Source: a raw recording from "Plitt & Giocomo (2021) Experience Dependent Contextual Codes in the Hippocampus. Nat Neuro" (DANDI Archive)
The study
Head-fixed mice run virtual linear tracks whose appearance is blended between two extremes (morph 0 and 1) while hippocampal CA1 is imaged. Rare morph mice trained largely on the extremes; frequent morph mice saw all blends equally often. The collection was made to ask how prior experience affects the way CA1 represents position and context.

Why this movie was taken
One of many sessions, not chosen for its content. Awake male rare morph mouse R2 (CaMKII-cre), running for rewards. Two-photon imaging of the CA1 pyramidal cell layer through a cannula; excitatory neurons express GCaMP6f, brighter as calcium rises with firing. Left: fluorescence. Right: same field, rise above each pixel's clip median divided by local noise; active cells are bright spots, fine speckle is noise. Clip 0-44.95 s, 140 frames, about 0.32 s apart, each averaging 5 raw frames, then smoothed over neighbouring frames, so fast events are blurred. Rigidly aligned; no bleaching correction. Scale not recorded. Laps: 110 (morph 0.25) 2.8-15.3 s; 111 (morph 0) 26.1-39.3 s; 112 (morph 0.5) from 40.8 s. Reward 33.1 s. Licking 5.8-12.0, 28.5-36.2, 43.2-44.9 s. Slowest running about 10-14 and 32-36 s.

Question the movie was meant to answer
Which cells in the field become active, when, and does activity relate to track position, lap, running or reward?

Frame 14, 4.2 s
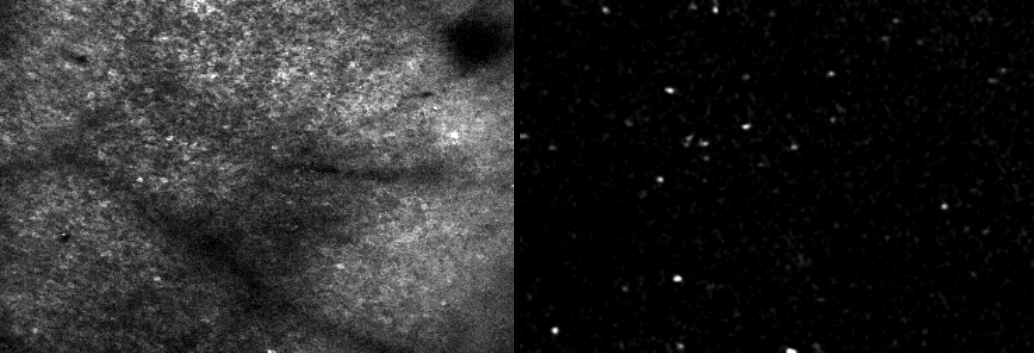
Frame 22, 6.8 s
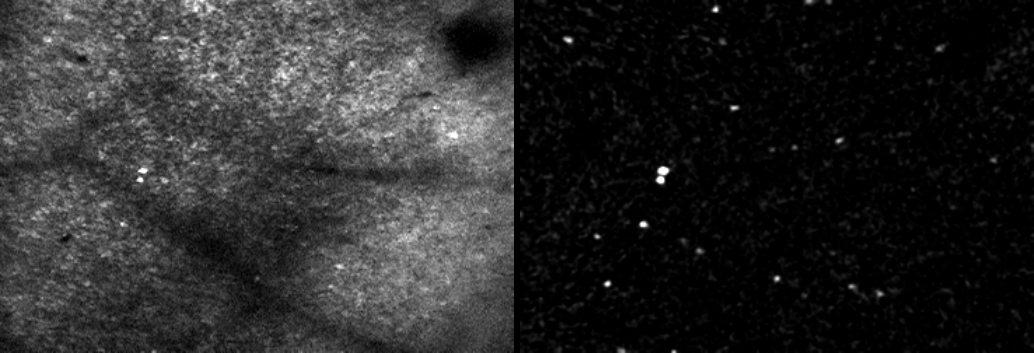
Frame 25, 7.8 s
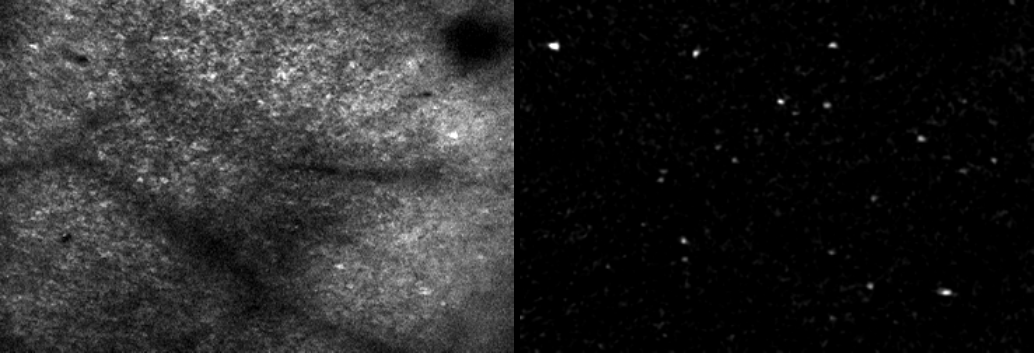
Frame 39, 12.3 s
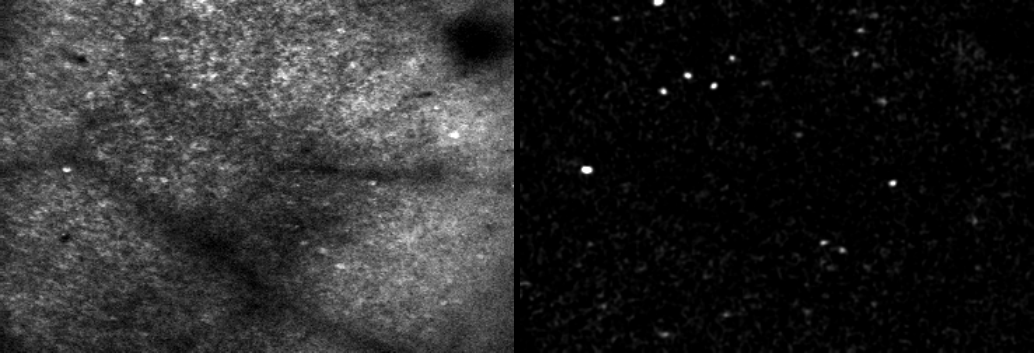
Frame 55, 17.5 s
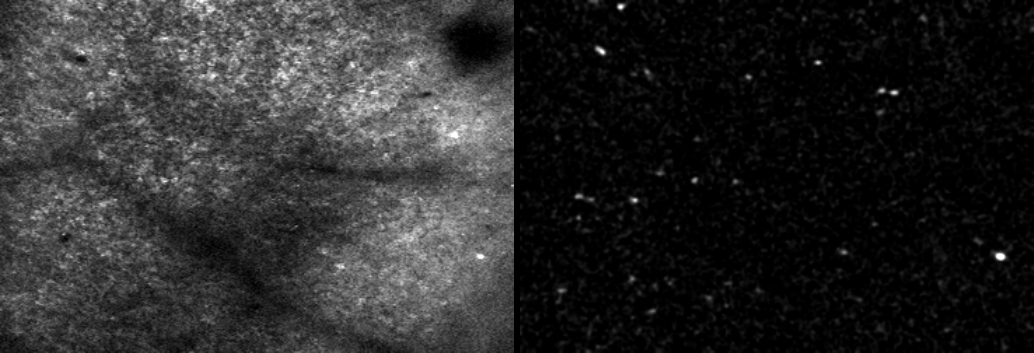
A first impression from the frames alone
A spatially tight, nearly synchronous group switches on as unrewarded licking stops. Seen: at 12.3-12.6 s four neighbouring cells are lit together in a small patch, and they fade together by 13.3 s. Licking stops at 12.0 s, running is near its slowest and no reward has come on this lap. The rest of the clip is mostly a staggered relay of scattered cells, so synchrony and anatomical closeness together are unusual. Inference: this could be a reward-omission or disengagement signal, a sharp-wave-ripple-like event during slowing, or shared local disinhibition. Smoothing prevents choosing between them.

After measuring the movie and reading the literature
Four neighbouring cells light together, chance not excluded
Once, as a mouse slowed and stopped licking without a reward, four nearby memory-area neurons brightened within about a third of a second of each other, but a cluster like this can arise by chance in so busy a clip, and with only one such lap it cannot be tied to the missing reward.

What cannot be tested comes first. The claim needs omission laps in number, unsmoothed frames and a field potential. The clips opened hold one unrewarded lap with a lick offset, frames are averaged and smoothed, and there is no field potential. Cause and mechanism are therefore untested.

What is seen is sound but narrow: four of four named CA1 neurons, in one event in mouse R2. They appear as discrete spots in both panels over flat surroundings, with group z peaking at 12.8 and nothing comparable elsewhere in the clip. In-plane shift is at most 0.15 px. Sharpness dips mildly, but equally in a second upper-field region. Averaging and smoothing could not create the spots; they do blur onsets and could make staggered cells look simultaneous, and excerpting one clip leaves a single lap.

Fitted through that smoothing, onsets are 11.82-12.18 s against a last lick at 12.0 s: three of four are not after it. The border cell and two distant cells fit to about 11.8 s, although two of those three fits are poor, and other cells began earlier, so activity is not confined to the patch.

Is the closeness remarkable? Among 398 events, shuffled onsets give a four-cell clump in 12-15% of runs and in 46-62% under looser definitions. Keeping brighter events lowers this to 1.7-5.7%, or 4.3-10.7% with a local shuffle. That goes against my reading. But linkage and window were fitted to a group already noticed, and at 30 px it is no longer one clump. In other mice clump counts lie near the shuffled mean: R3 1 against 1.16, R1 0 against 0.28, F2 2 against 1.2.

No reading of the cause gains clear support. There is no field-wide excess of onsets. The group is weak or silent at the rewarded lick offset and at the matched position on the next lap. This fits omission, morph or reward selectivity, or chance, and counts against simple morph-independent place fields. Six rewarded lick offsets in three other mice show no bunching.

The nearest paper opened, PMC12933062, finds no effect of proximity on CA1 place firing. PMC12229899 already describes omission- and speed-related firing without reliable anatomical bias. The source paper could not be opened.

My judgement, an inference: late-lap CA1 firing with chance adjacency, about 75%. A real local co-activation remains possible and would need the whole session.

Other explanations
Genuine local co-activation, by shared input or disinhibition (about 12%). For: compactness; brighter-event shuffle 1.7-4.3%. Against: distant cells start together with it; no repeat in the clip; shuffle rate up to 15% or more under other settings.
Reward-omission or disengagement signal (about 5%). For: unrewarded lap, coincides with the last lick, weak or absent at the rewarded lick offset at 36.2 s (group z 0.6 or less, one cell 2.7). Against: 3 of 4 onsets are not after the last lick. Needed test, alignment to last lick over many omission and rewarded laps, cannot be run: n=1, with position, speed, morph and reward confounded.
Sharp-wave-ripple-like event (about 5%). For: slowing; several onsets near 11.8 s. Against: no field-wide excess (6 onsets in 0.45 s, maximum elsewhere 12), onsets spread over more than 1 s across the field, mouse still moving at about 12 cm/s. Needed tests, field potential and raw frames, are not available.
Motion, focus or neuropil artefact (about 2%). For: mild sharpness drop in the upper field. Against: discrete spots in both panels, flat annulus, same drop in a control region without such a group.
One source counted four times (about 1%). Against: spots about 30 px apart with different onsets and decays.

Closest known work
Nearest, PMC12933062 (opened): two-photon imaging of almost 1,000 CA1 cells per mouse finds no relation between anatomical proximity and firing location; it reviews earlier claims of small clusters, including at past reward locations in rats. Same: local clustering in CA1. Different: freely moving mice and whole-session tuning, not momentary synchrony.
PMC12229899 (opened; Sosa, Plitt & Giocomo): CA1 cells in VR fire relative to reward, activity often differs between rewarded and omission laps, some follow the speed profile, and there is no reliable anatomical bias. Different: many laps, population statistics.
PMC9636178 (opened): removing reward changes CA1 maps, with licking as read-out. Different: extinction across laps.
PMC8893323 (source paper): could not be opened.
Left as new: only this single unrepeated four-cell coincidence, which is not a finding by itself.

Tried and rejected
A first detector missed one of the four cells; its counts (also) were discarded and a revised detector recovered all four. A check returned nothing and a check failed on a library argument; both analyses were redone. F3 was dropped for detector failure, R2's second file for length. Tested and not found: field-wide burst, repeat at the rewarded lick offset, activity at the matched position on lap 111, a focus change specific to the patch. Correction on re-checking: the other movies contribute six rewarded lick offsets, not five, and F2's clump count is above the null mean in one setting.

